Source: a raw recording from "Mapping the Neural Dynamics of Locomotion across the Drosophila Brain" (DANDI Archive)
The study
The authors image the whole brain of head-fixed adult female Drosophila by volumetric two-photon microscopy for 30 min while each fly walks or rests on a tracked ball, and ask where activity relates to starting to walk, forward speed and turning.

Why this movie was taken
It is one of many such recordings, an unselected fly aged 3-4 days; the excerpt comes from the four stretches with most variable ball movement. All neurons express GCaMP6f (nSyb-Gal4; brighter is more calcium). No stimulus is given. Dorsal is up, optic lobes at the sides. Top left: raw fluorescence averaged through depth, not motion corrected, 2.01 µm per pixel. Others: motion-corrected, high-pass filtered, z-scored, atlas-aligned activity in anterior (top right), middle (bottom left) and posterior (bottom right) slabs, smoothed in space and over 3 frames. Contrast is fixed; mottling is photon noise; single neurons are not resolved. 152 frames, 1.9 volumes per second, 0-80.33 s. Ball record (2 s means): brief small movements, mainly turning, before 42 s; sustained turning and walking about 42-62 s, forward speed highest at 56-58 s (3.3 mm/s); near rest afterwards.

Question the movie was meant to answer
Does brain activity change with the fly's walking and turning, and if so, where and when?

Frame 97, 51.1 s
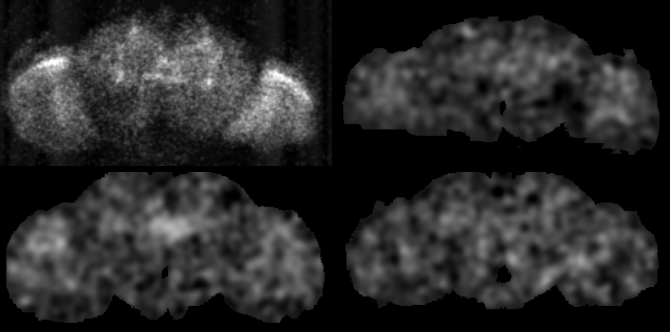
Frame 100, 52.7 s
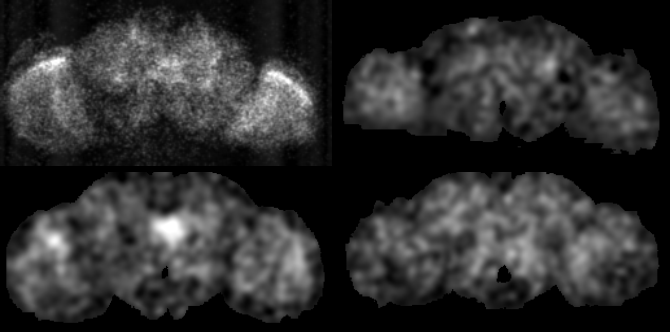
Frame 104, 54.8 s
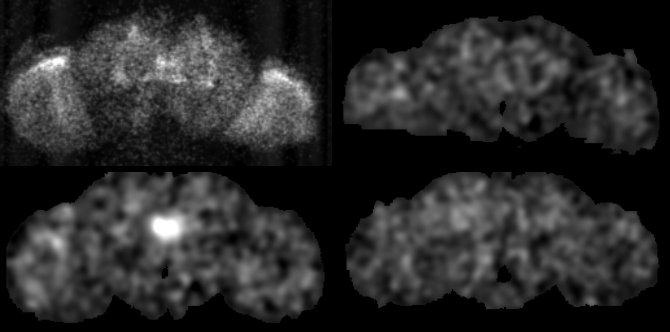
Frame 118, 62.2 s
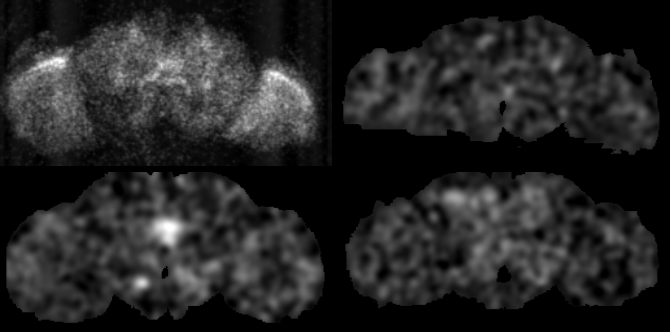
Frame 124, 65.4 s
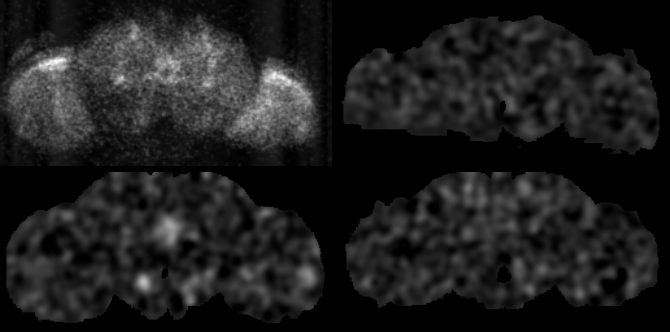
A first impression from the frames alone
Midline signal builds up over the walking bout and outlasts it by several seconds. The frames show the patch emerging at about 44 s, surviving the turning pause at 48-50 s (a weak arch at 50.0 s), becoming intense from 52.7 to 59.6 s, and staying strong at 62.2-63.8 s when the fly is near rest. It then drops quickly by 65.4 s and is gone by 68.6 s. The wider brain instead rises and falls with each turning episode. The earlier analysis found a much better match to turning summed with a memory of about 8 s (0.97) than to turning itself (0.61), and no long tail at this place in four other flies. The fast fall after 64.4 s shows that GCaMP6f decay cannot explain the plateau before it. Inference: central complex neurons may integrate turning, distance or arousal over a bout, or hold a goal or heading after stopping. One bout cannot separate these. Local tissue deformation near the oesophagus is a remaining alternative.

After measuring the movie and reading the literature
Fly-brain midline activity briefly outlasts one long walk
In one walking bout of one fly, a midline brain patch, probably part of the navigation centre, brightened and then faded about 2-3 seconds later than the rest of the brain; five other flies did not show this, and the cause is untested.

The tests that would establish the interpretation cannot be run here: other long bouts in this fly, the calcium-insensitive tdTomato channel its genotype includes, and a camera view of what the fly did after the ball stopped. What follows concerns 1 bout in 1 fly; 0 of 5 other flies repeat it.

The event is real. A midline patch above the oesophagus, probably fan-shaped body, emerges with turning at about 43 s, halves in the pause at 49 s, peaks at 54-58 s and is gone by 68 s. In raw frames without temporal smoothing the patch core is 49% above baseline during walking and 38% at 62-64.2 s, when surrounding central brain has returned to 1%. Normalisation, filtering and time averaging therefore did not create it. The raw panel still averages through depth and the slab averages planes, so layers or cell types may be mixed, and axial or local deformation is not excluded. No paired dark area and only small shifts argue against movement. The 80 s excerpt contains only this long bout.

The centre outlasts the flanks (77% against 50% of bout level in raw), but I drew those boxes after viewing. In the processed panel the core looks flat for two seconds before falling; in raw data a steady decline fits too. I tested whether this shape demands a switch. It does not: a saturating readout of forward speed with 3 s memory reproduces the tail, although it overestimates the 49 s pause twofold. Part of the processed core is clipped by the display.

Turning integration is not identified. Turning, forward speed, their sum and this fly's brain-wide activity, each with 3-6 s memory, correlate at 0.94-0.96. Nor is slowness exclusive to this place: 29% of responding positions keep at least 60% of their bout level, and the core ranks 94th percentile on that relative measure.

In the other flies the same place follows walking with no added memory (5 of 5), and after five bouts of 8-16 s its core keeps at most 26%. Two small, short-bout responses in fly 089 did outlast the brain. None of these flies walked for 20 s.

Post-walk grooming or similar movement remains plausible: a ventral spot brightens late and stays up past the core.

The nearest paper opened already reports locomotor memory from seconds to tens of seconds across the fly brain, with mostly short constants near the central complex. What is left as new is one slower example there. The source paper was not accessible.

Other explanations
1. Unrecorded behaviour after walking (grooming, proboscis, legs): about 30%, overlapping the main explanation. For: a ventral spot beside the oesophagus is 0.09 at 56.9 s, 0.21 at 59.6 s, 0.22 at 62.2 s, 0.10 at 70 s; ball turning is 3 deg/s at 62-64 s, 1 deg/s at 64-70 s; grooming activates ventral brain. Against: the spot outlives the core, and 3 deg/s recurs at 70-74 s with no patch. Not testable without the fly camera.

2. Ordinary walking response with saturation or clipping plus slow calcium decay: about 25%. For: saturating fit above; patch-brain r 0.86; lag 0.5 s. Against: the fit still needs 3 s memory; five flies need none; raw surrounding brain is already at 0.01 at 62-64.2 s.

3. Deformation or focus: about 5-8%. For: nearby oesophagus; depth-averaged raw panel; only rigid in-plane shift was tested. Against: raised dF/F with no paired dark area, stable centroid. myr::tdTomato is in the genotype but not in the movie: decisive test not run.

4. Heading bump, under 5%: centroid stays at x 166.8-170.0, though turning is unsigned.

5. Goal-like bump, under 5%: no goal measured.

6. Glia: disfavoured; nSyb-Gal4 is neuronal, and published glial time courses are minutes.

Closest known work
Nearest: PMC10495430 (passages opened). Same: neurons in walking flies have individual locomotor time constants (41% under 4 s, 31% above 20 s), and mean activity matches running filtered with 6 s (r 0.90), so multi-second memory of walking is already published. Differs: nuclear calcium; cells near the bridge/fan-shaped body mostly have SMALL constants. Left as new: one example of a slower signal in the central-complex neuropil than in the surrounding brain.

Others opened:
- PMC10168698: central-complex components activate at walk onset; global activity follows walk rather than start or end; no post-walk persistence in passages read.
- PMC6395010: up/down switching in nodulus and bridge, voltage, flies not walking.
- PMC10881393: FC2 goal bump stable in fan-shaped body during virtual rotation; warns of apparently persistent middle columns, suspected unintended CsChrimson stimulation (no CsChrimson here).
- PMC13558081: FC2 goals in odour navigation.
- PMC12148942: glia in EB and FB integrate activity over minutes.

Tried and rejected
Rejected:
- Turning integration as the unique model.
- Abrupt hold-and-release as a required explanation: a saturating readout reproduces it.
- Z-scoring, high-pass or 3-frame averaging as the sole source: the tail is in raw frames without temporal smoothing.
- Rigid in-plane motion (at most 0.75 px); repeated frames (minimum difference 6.1).
- Common property of this location: 0 of 5 flies.

Cannot be run here: other long bouts in this fly; the tdTomato channel; fly camera; signed turning; single-plane data; driver lines. Not used: fly 105's short-bout ratios (amplitude 0.00 and 0.03).

